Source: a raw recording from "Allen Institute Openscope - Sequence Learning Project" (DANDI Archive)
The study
Head-fixed mice on a running wheel passively watch three 2 s natural movie clips (A, B, C). Two-photon imaging of four visual cortical areas, before and after training on the fixed sequence A-B-C, is used to ask whether neurons come to predict a learned sequence and whether this is common to several areas.

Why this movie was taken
It is one excerpt of many, not chosen for its content, from a random-order session after 3 recorded training sessions, 58 min in. Awake female mouse 687158 (133 days; Cux2-CreERT2;Camk2a-tTA;Ai93), anteromedial visual cortex (AM), 163 µm deep. GCaMP6f in upper-layer excitatory neurons brightens when a cell fires. Left: fluorescence. Right: same field as dF/F against each pixel's clip median, 0% black to +50% white; flickering speckle is noise. 142 frames, about 0.42 s apart, each averaging 4 raw frames; 1.17 µm pixels; motion-corrected, cropped, shrunk, smoothed. Sustained activity may be hidden in dF/F. Stimuli change every 2 s from 0.8 s (C already on): B A B C B C A C C B C C grey C C A B A grey B grey grey C A B A grey B C C (last at 58.8 s). Running speed 0 throughout.

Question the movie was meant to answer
Which cells, if any, change fluorescence, when, and is there any consistent relation to the clips or grey screen?

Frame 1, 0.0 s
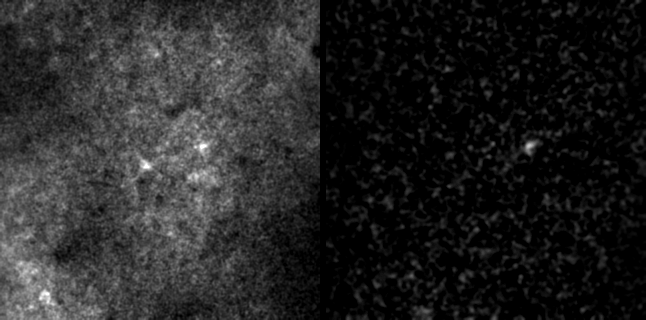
The tissue is layer 2/3 of AM, a higher visual area, where excitatory pyramidal neurons combine input from primary visual cortex, neighbouring cells and other cortical areas. When one of these neurons fires, calcium enters through voltage-gated channels and binds GCaMP6f, which brightens within about a tenth of a second and fades over several tenths or longer, so each 0.42 s frame blurs individual spikes together. In upper layers firing is typically sparse, with each stimulus driving few cells. The clips come in random order, so a cell tied to one clip should respond at its repeats whatever came before, while spontaneous firing should not follow them.

At present the network is nearly quiet, with clip C already on and the mouse still. One neuron near the centre stands clearly above its own median in dF/F, so it has probably just fired or is firing; its onset precedes the excerpt, so C cannot be credited yet. A similarly bright neighbour shows no matching dF/F rise, so its brightness probably reflects high resting indicator, or steady activity that the median hides. Toward one corner, a ring-shaped soma fits GCaMP filling cytoplasm but not nucleus, and it too is near baseline. Dim surrounding fluorescence is probably neuropil, with blood vessels likely shading the darker patches.

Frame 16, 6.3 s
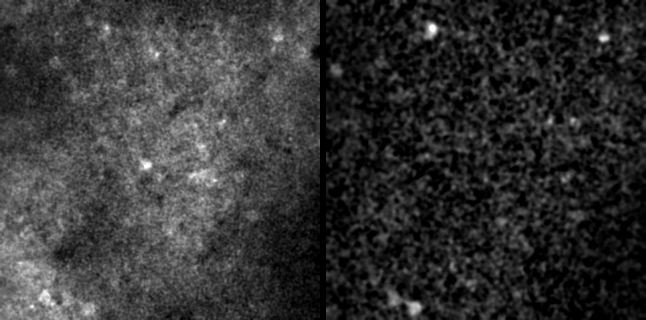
The network moves from near silence to a loose burst of activity in which different neurons take brief turns. The initially active neuron has faded by 0.4 s. A cell to its other side brightens at 0.8 s, right at B's onset and probably too early for B to have driven it, and is quiet a frame later, as expected for a short spike burst followed by calcium clearance. A cell in the upper part of the field then fires for a single frame at 2.5 s, 1.7 s into B. Late in A two neurons near the field edges brighten (4.2 s), followed by a third high on the arbour-free side opposite the corner soma (4.6 s, 1.8 s in). Another follows just after B returns, and by 6.3 s several more scattered cells are active.

Fluorescence also rises by about 6% across the field at 6.3 s, probably because many unresolved dendrites and axons carry calcium at once. The tissue structure looks unchanged, so a focus shift is not needed. The first B showed no such rise at the same point, so this is not a reliable B response; a spontaneous or arousal-linked fluctuation is possible, without running.

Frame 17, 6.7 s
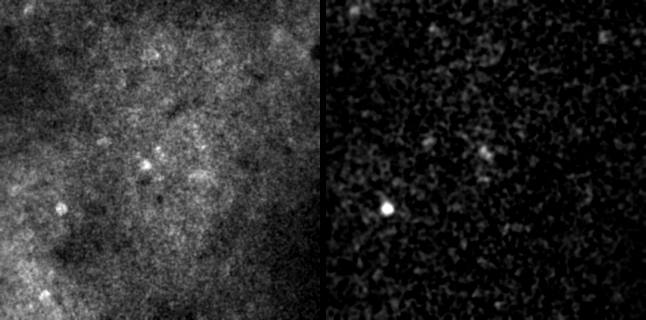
The burst passes to a new set of neurons as the second B presentation ends. On the side of the field opposite the right edge, in the lower half, one neuron goes from baseline to the strongest dF/F signal in a single frame, and its round soma is now plain in fluorescence too. A rise this fast and confined to one cell probably reflects several closely spaced spikes. Weaker rises appear in a pair of spots near the steadily bright central neuron, and in a cell by the upper corner.

The cells that were active at 6.3 s have dimmed sharply, as GCaMP6f can after brief firing, and the raised background has fallen with them. That suggests the shared neuropil activity was brief, although a small focus shift could also dim some cells while revealing others.

C starts at about 6.8 s, so this frame is mostly late B or may straddle the switch. One event cannot assign the strong cell to either clip.

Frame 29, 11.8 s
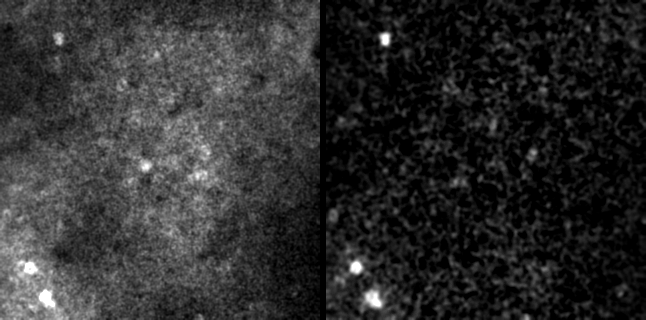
The network drops back to sparse activity and then recruits a new group about 1 s into the second C shown here (from 10.8 s). By 11.8 s three neurons are far above their medians: the ring-shaped soma near the corner, a close neighbour, and a distant cell near the opposite end of the same side. The ring soma was already rising at 11.4 s, one frame before the other two, and now looks filled and bright, probably from a strong spike burst; their near-shared timing could reflect common input or chance.

The C that began at 6.8 s brought out other cells: two modest ones below centre at 7.6 s, then by 8.4 s a cell beside the steadily bright neuron and one at the field edge. None of the three was strongly active at 7.6 s, at a similar point in that clip, so this is not yet a reliable C response.

B in between is not silent. Early in it two cells on the corner side fire (9.7 s), and late in it a few upper cells do. One of these, at 10.5 s, also fired at 2.5 s, both 1.7 s into B, although it showed nothing at that point in the B from 4.8 s. The strong cell at 6.7 s does not return late in this B, which weakens a late-B link.

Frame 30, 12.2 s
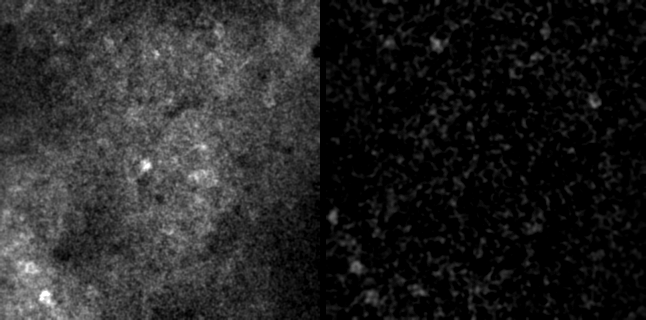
The burst ends almost as abruptly as it began: all three neurons that were strongly active 1 s into C lose most of their dF/F by 1.4 s, while C is still playing. They had probably stopped firing, or nearly so, leaving pumps and buffers to clear calcium as GCaMP6f unbinds it. Of the two corner neighbours, one keeps a weak ring of residual signal in its cytoplasm and the other is only slightly above its median, though its soma still looks bright; the distant cell has almost vanished.

Only modest activity replaces them: a ring-shaped cell toward the opposite edge, another in the upper part of the field, and a slightly stronger edge cell that was already faintly raised. Background dF/F also falls, so a small focus shift may contribute to this exchange, although the steadily bright central neuron barely changes.

If C drove these three cells, it did so only briefly within the clip. A follows at 12.8 s; the next C, from 14.8 s, offers a direct test.

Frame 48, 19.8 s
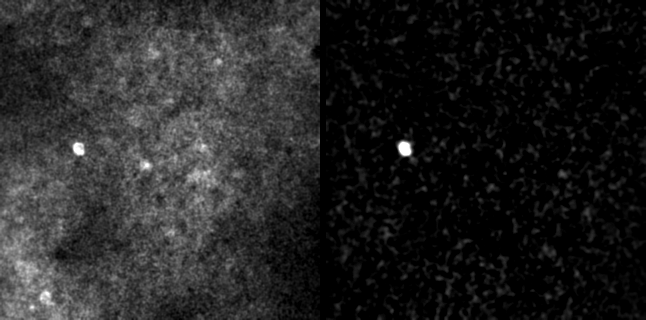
One neuron, on the same side of the field as the corner neighbours but at mid-height, enters a run of strong, separate bouts while the rest of the network stays nearly quiet. It is at baseline at 15.5 s, faintly raised at 16.0 s, and jumps to nearly double its median by 16.4 s, 1.6 s into C. It stays there for one more frame as the next C begins, then is almost back to baseline by 17.7 s. A second, smaller bout peaks at 18.5 s, late in that C, and a third, about as strong as the first, builds from 19.4 to 19.8 s in B. Each bout is probably a cluster of spikes, and the fall between them shows that the cell clears its calcium within about a second. A focus shift is unlikely, since nothing around it rises similarly.

The bouts span two Cs and the start of B, at different times within each clip, so no single clip or movie moment explains them; a slow internal state or recurrent drive might.

Before this, an upper-edge neuron fires briefly at 14.3 s, 1.5 s into A. At 16.0 s, 1.2 s into C, the three cells active at 11.8 s stay near baseline, weakening their C link.

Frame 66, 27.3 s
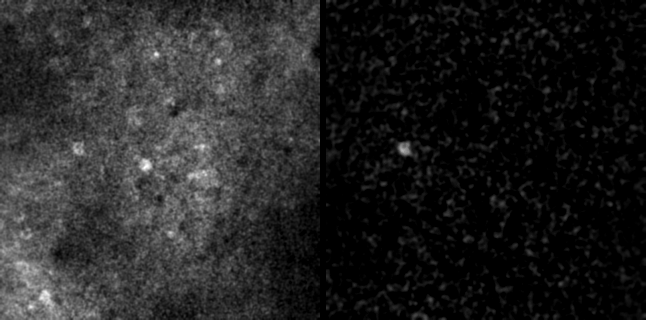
The mid-height neuron recovers and then keeps firing in separate bouts. It is near baseline by 20.6 s, rises modestly at 21.0 s, fades by 22.3 s, and then flares to its strongest level at 23.1 s before falling almost to baseline by 24.0 s. It returns modestly in grey at 25.2 s, is silent by 25.7 s, and comes back with a ring-shaped soma at 27.3 s. Repeated short spike bursts explain this well.

Three of these returns lie 0.2 to 0.5 s into C, although the 23.1 s bout was already beginning just before that clip. The cell was also quiet through the C from 10.8 s, strong during B at 19.8 s and active in grey at 25.2 s, so C may favour its firing without reliably evoking it.

A second neuron, across the field, rises abruptly at 22.7 s, also just before C, stays high until 23.6 s and decays over the next second; shared drive or chance could explain the coincidence. A third, farther toward that edge, peaks at 21.9 s after several weaker rises. The three neurons active at 11.8 s stay near baseline, further weakening their C link. Grey is not silent: an upper cell fires clearly at 26.5 s, 1.7 s into it.

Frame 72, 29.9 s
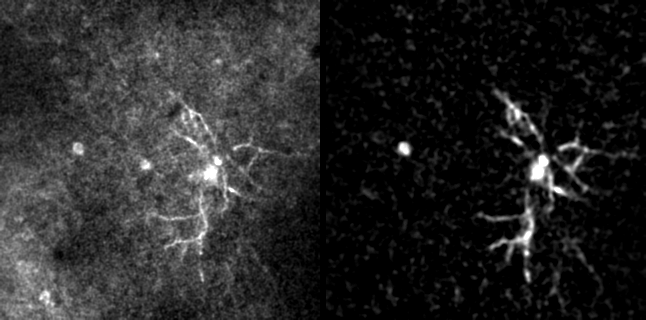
One neuron to the side of the steadily bright central cell undergoes a very large calcium rise that lights much of its dendritic tree, whereas earlier events were seen only as cell bodies. Faint branches appear at 29.4 s, and by 29.9 s two adjoining bright bodies, probably a soma with either a thick dendrite or a second cell, sit at the centre of a branching arbor. A strong spike burst propagating back into the dendrites, perhaps with a dendritic calcium spike, would explain this. Soma and branches rise together at this frame rate, each to about a third of its peak at 29.4 s, so the movie cannot show where the event began. Focus shift alone is unlikely, as the surrounding tissue looks similar.

The mid-height neuron falls to baseline by 28.2 s, saturates again about 0.2 s into the next C and is fading by 29.9 s. That makes four successive C clips with activity near their start, strengthening but not proving its link to C, because C has also filled most of this stretch. The arbor's neuron stayed quiet in those earlier C clips, so C does not reliably drive it.

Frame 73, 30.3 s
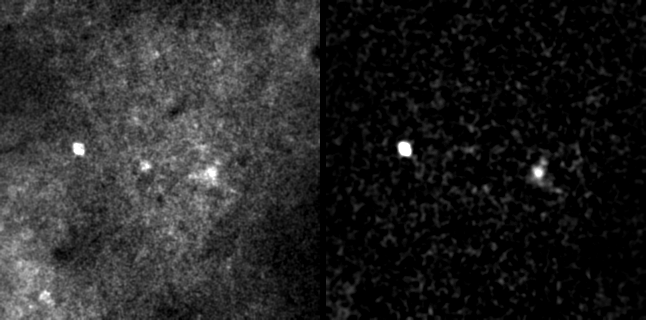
The large dendritic event ends within one 0.42 s frame, so the neuron's branches have shed more than nine-tenths of the signal that lit them. The arbor is gone from dF/F, except perhaps for a short stub. The larger bright body still shows most of its signal, although display clipping hides how high it peaked, so this is probably the soma. Thin dendrites have a high ratio of membrane to volume, so pumps and diffusion can clear them faster than the cell body. The adjoining smaller body loses about two thirds of its signal, following the branches more than the soma, which fits a thick dendrite somewhat better than a second cell. A focus shift is again unlikely, because the steadily bright central cell and surrounding tissue hardly change.

Meanwhile the mid-height neuron rebrightens instead of continuing to fade, saturating its dF/F 1.5 s into the same C. It has probably fired a second burst. Firing at both early and late points in C fits a general preference for the clip or intermittent internal drive better than locking to one moment in it.

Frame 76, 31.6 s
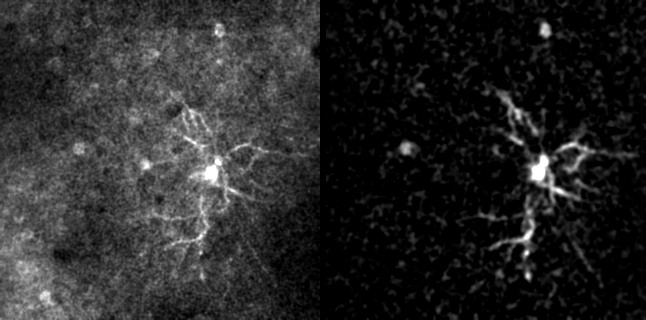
The arbor neuron fires again, and its dendrites refill with calcium along what look like largely the same branches. Its soma is still fading at 30.7 s. By 31.1 s, about 0.3 s into A, soma and branches are bright together, and by 31.6 s the tree is brighter and extends further. A second spike burst, probably sustained across both frames, would explain this; dendritic spikes may contribute, but the frames are too slow to show where it starts. The smaller body again follows the branches, supporting a thick dendrite of the same cell. Gaps in the tree probably mark dendrites leaving the focal plane, although in other layer 2/3 cells back-propagating spikes fail to load some branches with calcium (PMC8979587). With one event in C and one in A, the cell now looks less clip-selective than intermittently excitable.

The mid-height neuron dims at 30.7 s, saturates at 31.1 s and is weak by 31.6 s. Its new burst in A loosens its link to C, although firing begun in C may have carried over. Its opposite change from the arbor argues against a shared focus shift. The upper-edge cell that fired at 14.3 s, 1.5 s into the previous A, brightens again at 31.6 s, 0.8 s into this one; two As are too few to call it an A response.

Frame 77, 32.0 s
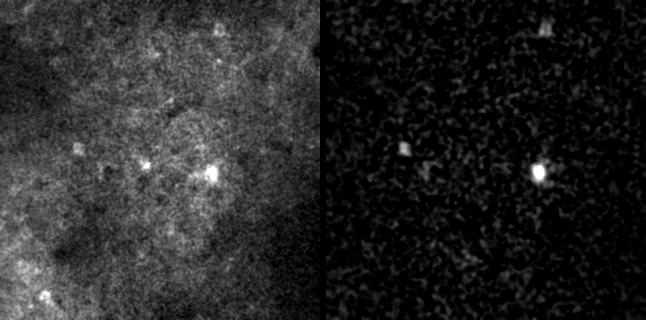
The arbor neuron's second event ends as the first did: its dendrites lose about nine-tenths of their signal within one frame while the soma stays saturated in dF/F, 1.2 s into A. The spike burst has probably stopped or weakened, leaving thin branches to clear calcium quickly while the larger soma holds it longer. The soma is brighter now than after the first event, so the second burst may have been longer or stronger, or the soma may still be firing without filling the branches. The smaller body fades with the branches again, which fits a thick dendrite.

Such a quick loss does not need a focus shift. GCaMP6f in other transgenic mice falls by half in about 0.14 s after a visual response (PMC4177405), so one 0.42 s frame can remove most of it, and the surrounding tissue keeps its structure here.

The mid-height neuron remains weakly active, and the upper-edge cell dims. No new cell is recruited, so A evokes no broad response here.

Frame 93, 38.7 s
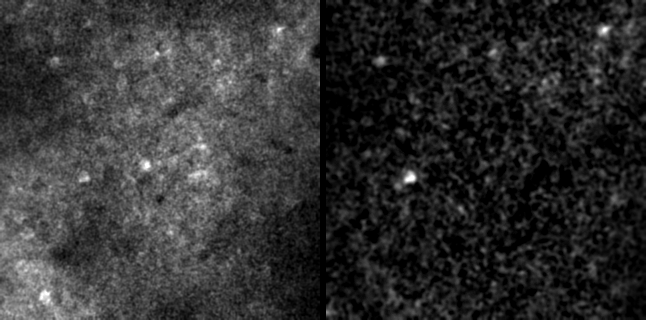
The large dendritic event dies away, and activity returns to brief, isolated turns by different neurons. The arbor neuron's soma holds calcium longer than its branches: it is still more than a third above its earlier baseline 0.4 s into B (33.2 s), rises slightly again at 34.5 s and is near baseline only by about 36 s. When A returns (34.8 s), its arbor stays dark, weakening any link to A.

The mid-height neuron also fades during B, then returns modestly late in A at 36.6 s. This further weakens its preference for C. In that frame a ring-shaped neuron below centre, weakly raised since 35.8 s, saturates; it declines through the first 0.6 s of grey. It was silent throughout the previous A and had been active weakly in earlier Cs, so A does not reliably drive it.

During grey, cells near the upper corner and the upper side start to brighten by 37.9 to 38.3 s, and by 38.7 s the corner cell has peaked and a neighbour below the mid-height neuron has joined. The first of these clearly began to fire without clip input; the last frame may touch B's onset. Background dF/F is slightly raised at 38.7 s, probably from diffuse neuropil activity.

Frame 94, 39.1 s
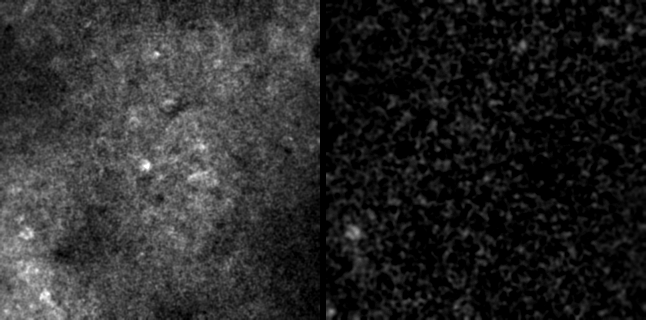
The scattered activity at the end of grey collapses as B begins: all three small bodies that stood out at 38.7 s (the neighbour below the mid-height neuron, the upper-corner cell and a weaker one on the opposite upper side) reach or nearly reach baseline by 39.1 s. B started about 0.3 s ago, but suppression by the clip is not needed to explain this.

If firing simply stopped, GCaMP6f could clear this much within one frame: in other transgenic mice its fluorescence halves in about 0.14 s (PMC4177405), and brief bursts elsewhere in this movie also fade to about a tenth in one frame. The steadily bright neuron and the surrounding tissue keep their structure, so a focus shift is not indicated, and the reading that some of these cells fired during grey still stands. Background dF/F falls at the same time, probably because shared neuropil activity has ended too.

Only one ring-shaped soma, between the mid-height neuron and the corner pair, rises modestly, probably from weak firing. B evokes no broad early response.

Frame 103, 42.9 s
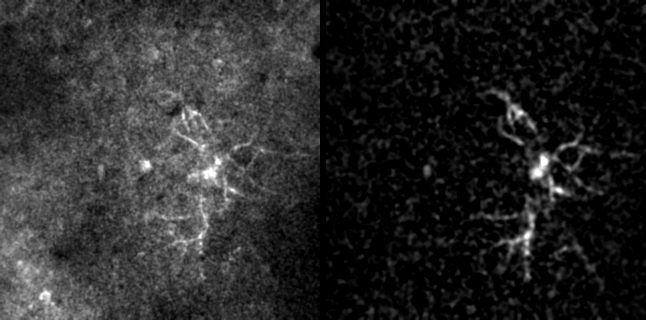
The arbor neuron probably fires again with no movie clip on the screen, about 2 s into continuous grey that began at 40.8 s. At 42.9 s calcium fills its soma, the adjoining thick body and branches on several sides, as in its C and A events. Strong spiking propagating into the dendrites, perhaps with dendritic spikes, fits this better than drive from one clip, so recurrent input or internal state may trigger it.

A different pair of neurons precedes it. At 42.1 s two nearby somata brighten sharply, the stronger with a short process. The weaker is nearly gone by 42.5 s and the stronger by 42.9 s. They lie clearly apart from the arbor's soma while the steadily bright neuron stays put, so lateral drift is not the cause. Their timing may reflect local coupling or chance.

Earlier, the upper-edge cell that fired in two As (14.3 and 31.6 s) saturates 0.7 s into B and is gone by 40.4 s, so it is not selective for A. The network is then almost silent until 41.7 s, so the switch to grey evokes no prompt response.

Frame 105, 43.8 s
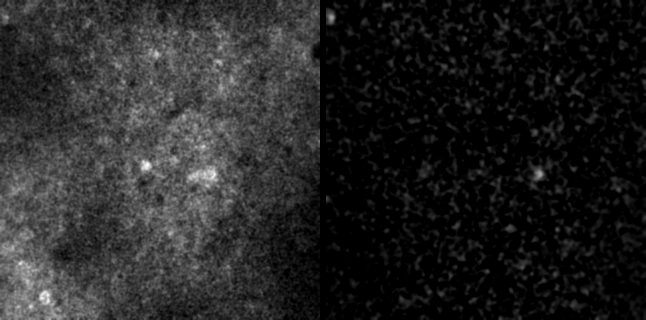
The arbor neuron's third large event ends during the continuous grey screen. Its branches lose nearly all their dF/F by 43.3 s, while the soma stays bright and then weakens clearly by 43.8 s. The spike burst has probably stopped, with thin dendrites clearing calcium sooner than the larger soma. A short stub toward the smaller body remains at 43.3 s before fading, further supporting a thick dendrite of the same cell. The steadily bright neuron and the vessel-like dark patch beside the upper branches stay much the same, so a focus shift is less needed here, though a small one could still hasten the branches' disappearance.

Branches going dark before the soma has now followed events in C, A and grey, so the decay probably reflects the cell's own calcium handling rather than the stimulus.

A distant cell near the lower edge appears briefly at 43.3 s, and a corner cell at 43.8 s. Otherwise the network is quiet, so continued grey brings only sparse, probably spontaneous activity.

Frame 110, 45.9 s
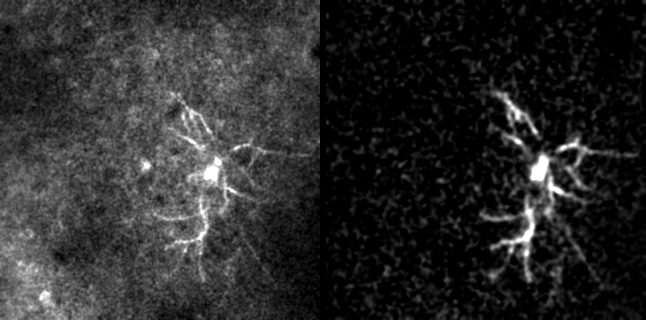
The arbor neuron is silent through the end of grey and the start of C, then fires its fourth large event. Its soma is near baseline by 44.2 s and stays dark 0.2 s into C. At 45.4 s, calcium rises faintly in the smaller body, soma and branches, and by 45.9 s it saturates the soma and fills the tree more strongly than in any earlier event. The dendrites radiating on several sides are probably the basal branches of a pyramidal cell. A strong burst of back-propagating spikes, perhaps with dendritic spikes, fits this regenerative-looking growth.

The timing matches its first event, which was also faint 0.6 s into C and full at 1.1 s. Most other C clips left this cell quiet, and A and grey also had events, so C may occasionally trigger an excitable cell, or the match is chance.

A focus shift is unlikely to explain the surge: the bright neuron and the tissue away from the branches look unchanged, and the soma rises with the tree. No other neuron joins strongly, so C evokes no broad response.

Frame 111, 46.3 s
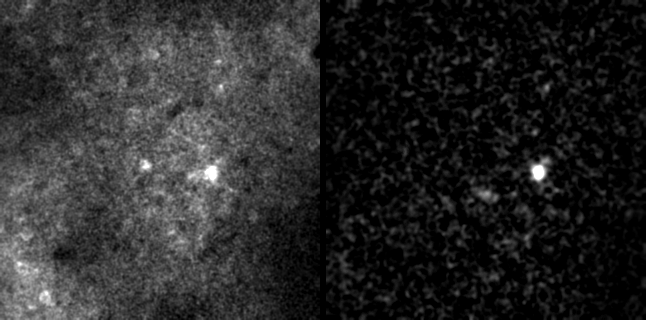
The arbor neuron's fourth large event collapses as the others did. Within one frame its branches lose more than four fifths of their signal, while the now compact, round soma stays saturated in dF/F 1.5 s into C. The burst has probably stopped or weakened, with thin dendrites clearing faster than the soma, though the soma could still be firing without filling its branches. The smaller adjoining body has faded to less than half, again following the branches, as a thick dendrite would.

This is the fourth time that the branches have gone dark a frame after their peak while the soma stayed bright, in C, A, grey and now C. Such a repeatable order fits the cell's own calcium clearance better than four chance shifts of focus, and the surrounding tissue shows no clear shift here.

A weak, diffuse patch rises below the steadily bright neuron, over a dark, vessel-like spot, possibly neuropil or an out-of-focus cell. The event stays confined to one neuron, and C recruits no clear group.

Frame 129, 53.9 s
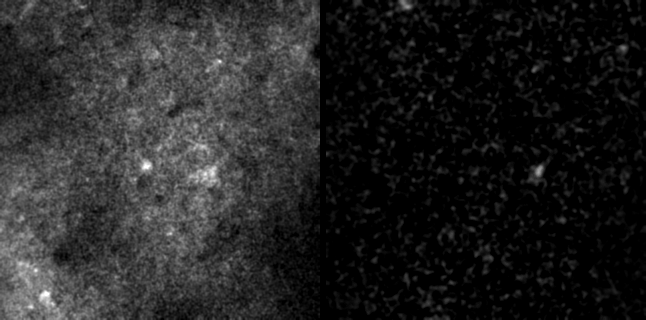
The arbor neuron recovers partly, then fires again during B, so its large calcium rises have now occurred in all three clips and in grey. Its soma decays through A and is still slightly raised at 48.8 s. From 49.2 s, 0.4 s into B, soma, thick process and branches brighten together. The soma saturates for three frames, but the branches reach only about a third of their earlier level until 50.1 s and are dark at 50.5 s, so the burst was probably weaker or more spread out. Intermittent excitability or internal drive now fits better than the C-triggered response suggested at 45.9 s.

The soma fades by 52.2 s and rises again 0.2 s into grey (53.0 s) with faint branches, still decaying at 53.9 s; this probably reflects a few spikes.

Other cells take brief turns. The ring-shaped neuron below centre saturates 0.3 s into A (47.1 s), and the upper-edge cell fires late in that A (48.4 s), its third A event, and again just after the next A ends (53.0 s). In that next A a corner-side soma (51.3 s), the upper-margin cell last seen late in A at 4.6 s (51.7 to 52.2 s) and another upper cell (52.2 s) brighten. A fires a few cells more than once but none in every repeat. A thin streak at 52.2 and 52.6 s is probably an active dendrite.

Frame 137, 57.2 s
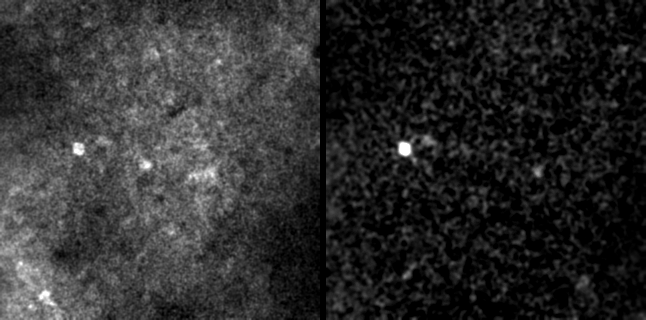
One neuron on the mid-height side of the field fires strongly as C returns. It is near baseline through the previous B, and its compact soma saturates dF/F by 57.2 s, about 0.4 s into the clip. Its position fits the earlier mid-height neuron, which was also active early in four successive C clips. The cell's near-silence in the C from 44.8 s, and its earlier bursts in A and B, make this an unreliable preference for C at most. A weak patch beside it may be one of its processes or a neighbour.

Before this, the neuron across the field that fired around 23 s saturates 0.3 s into B and is almost gone by 55.5 s. Its earlier activity spanned two Cs, so it follows no one clip; the quick decay is within reach of GCaMP6f after a brief burst.

The arbor neuron's soma rises again at 54.7 s, in late grey, with faint branches, then decays through B until 56.8 s and is slightly raised at 57.2 s. These are far smaller dendritic signals than in its large events, so any firing was probably weak. Neither B nor C recruits a group.

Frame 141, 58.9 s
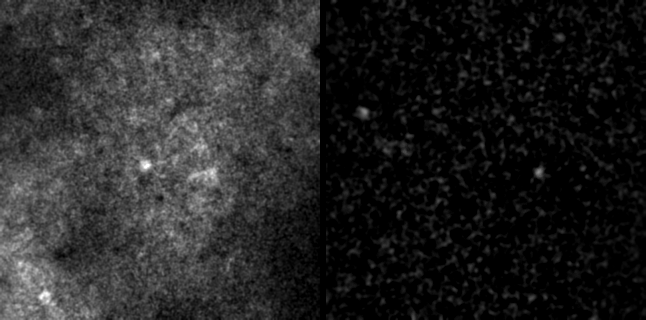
The mid-height neuron probably fires at least twice during this C, then goes dark as the next C begins. After saturating at 57.2 s it fades by 57.6 s, is a weak ring-shaped soma at 58.1 s and is bright again at 58.5 s, 1.7 s into the clip. By 58.9 s, about 0.1 s after C's repeat, it is only about a tenth above its median. Calcium clearance after a brief burst can account for that, since the cell fell as fast after earlier bouts and the surrounding tissue shows no sign of a focus shift. Bouts both early and late in C again argue against a response locked to one movie moment.

The weak patch beside it fades while the soma rebrightens, so it is more likely a neighbour than one of its processes.

The arbor neuron shows a small rise at 58.5 s in its soma and thick process, with branches barely lit, probably a few spikes. Overall, this excerpt shows sparse, intermittent firing, with at most one neuron loosely favouring C.

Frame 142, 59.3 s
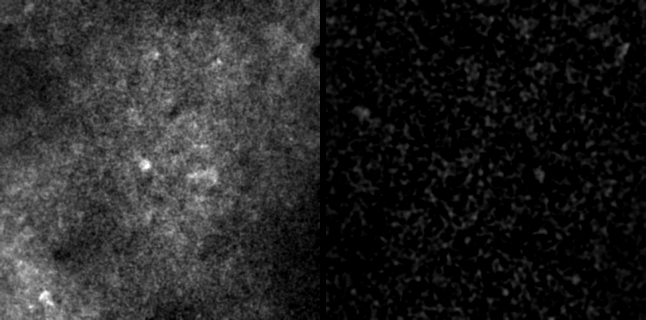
The network settles to near silence about 0.5 s into the last C, with no cell strongly active. The compact signal at what is probably the arbor neuron's soma dims to a faint patch and its branches stay dark, as expected if its few spikes have ended and calcium is being cleared. A small soma on the upper part of the mid-height neuron's side also weakens and spreads into a diffuse patch, while the steadily bright neuron and the surrounding tissue are unchanged.

The mid-height neuron does not return, although it was active by this point in several earlier Cs. That again weakens its link to C, although the clip is only a quarter played when the movie ends. The corner soma still looks bright in fluorescence but shows no dF/F rise, so that probably reflects resting indicator. Only a faint patch rises near the opposite upper edge, too weak to call firing. This C recruits no group so far.

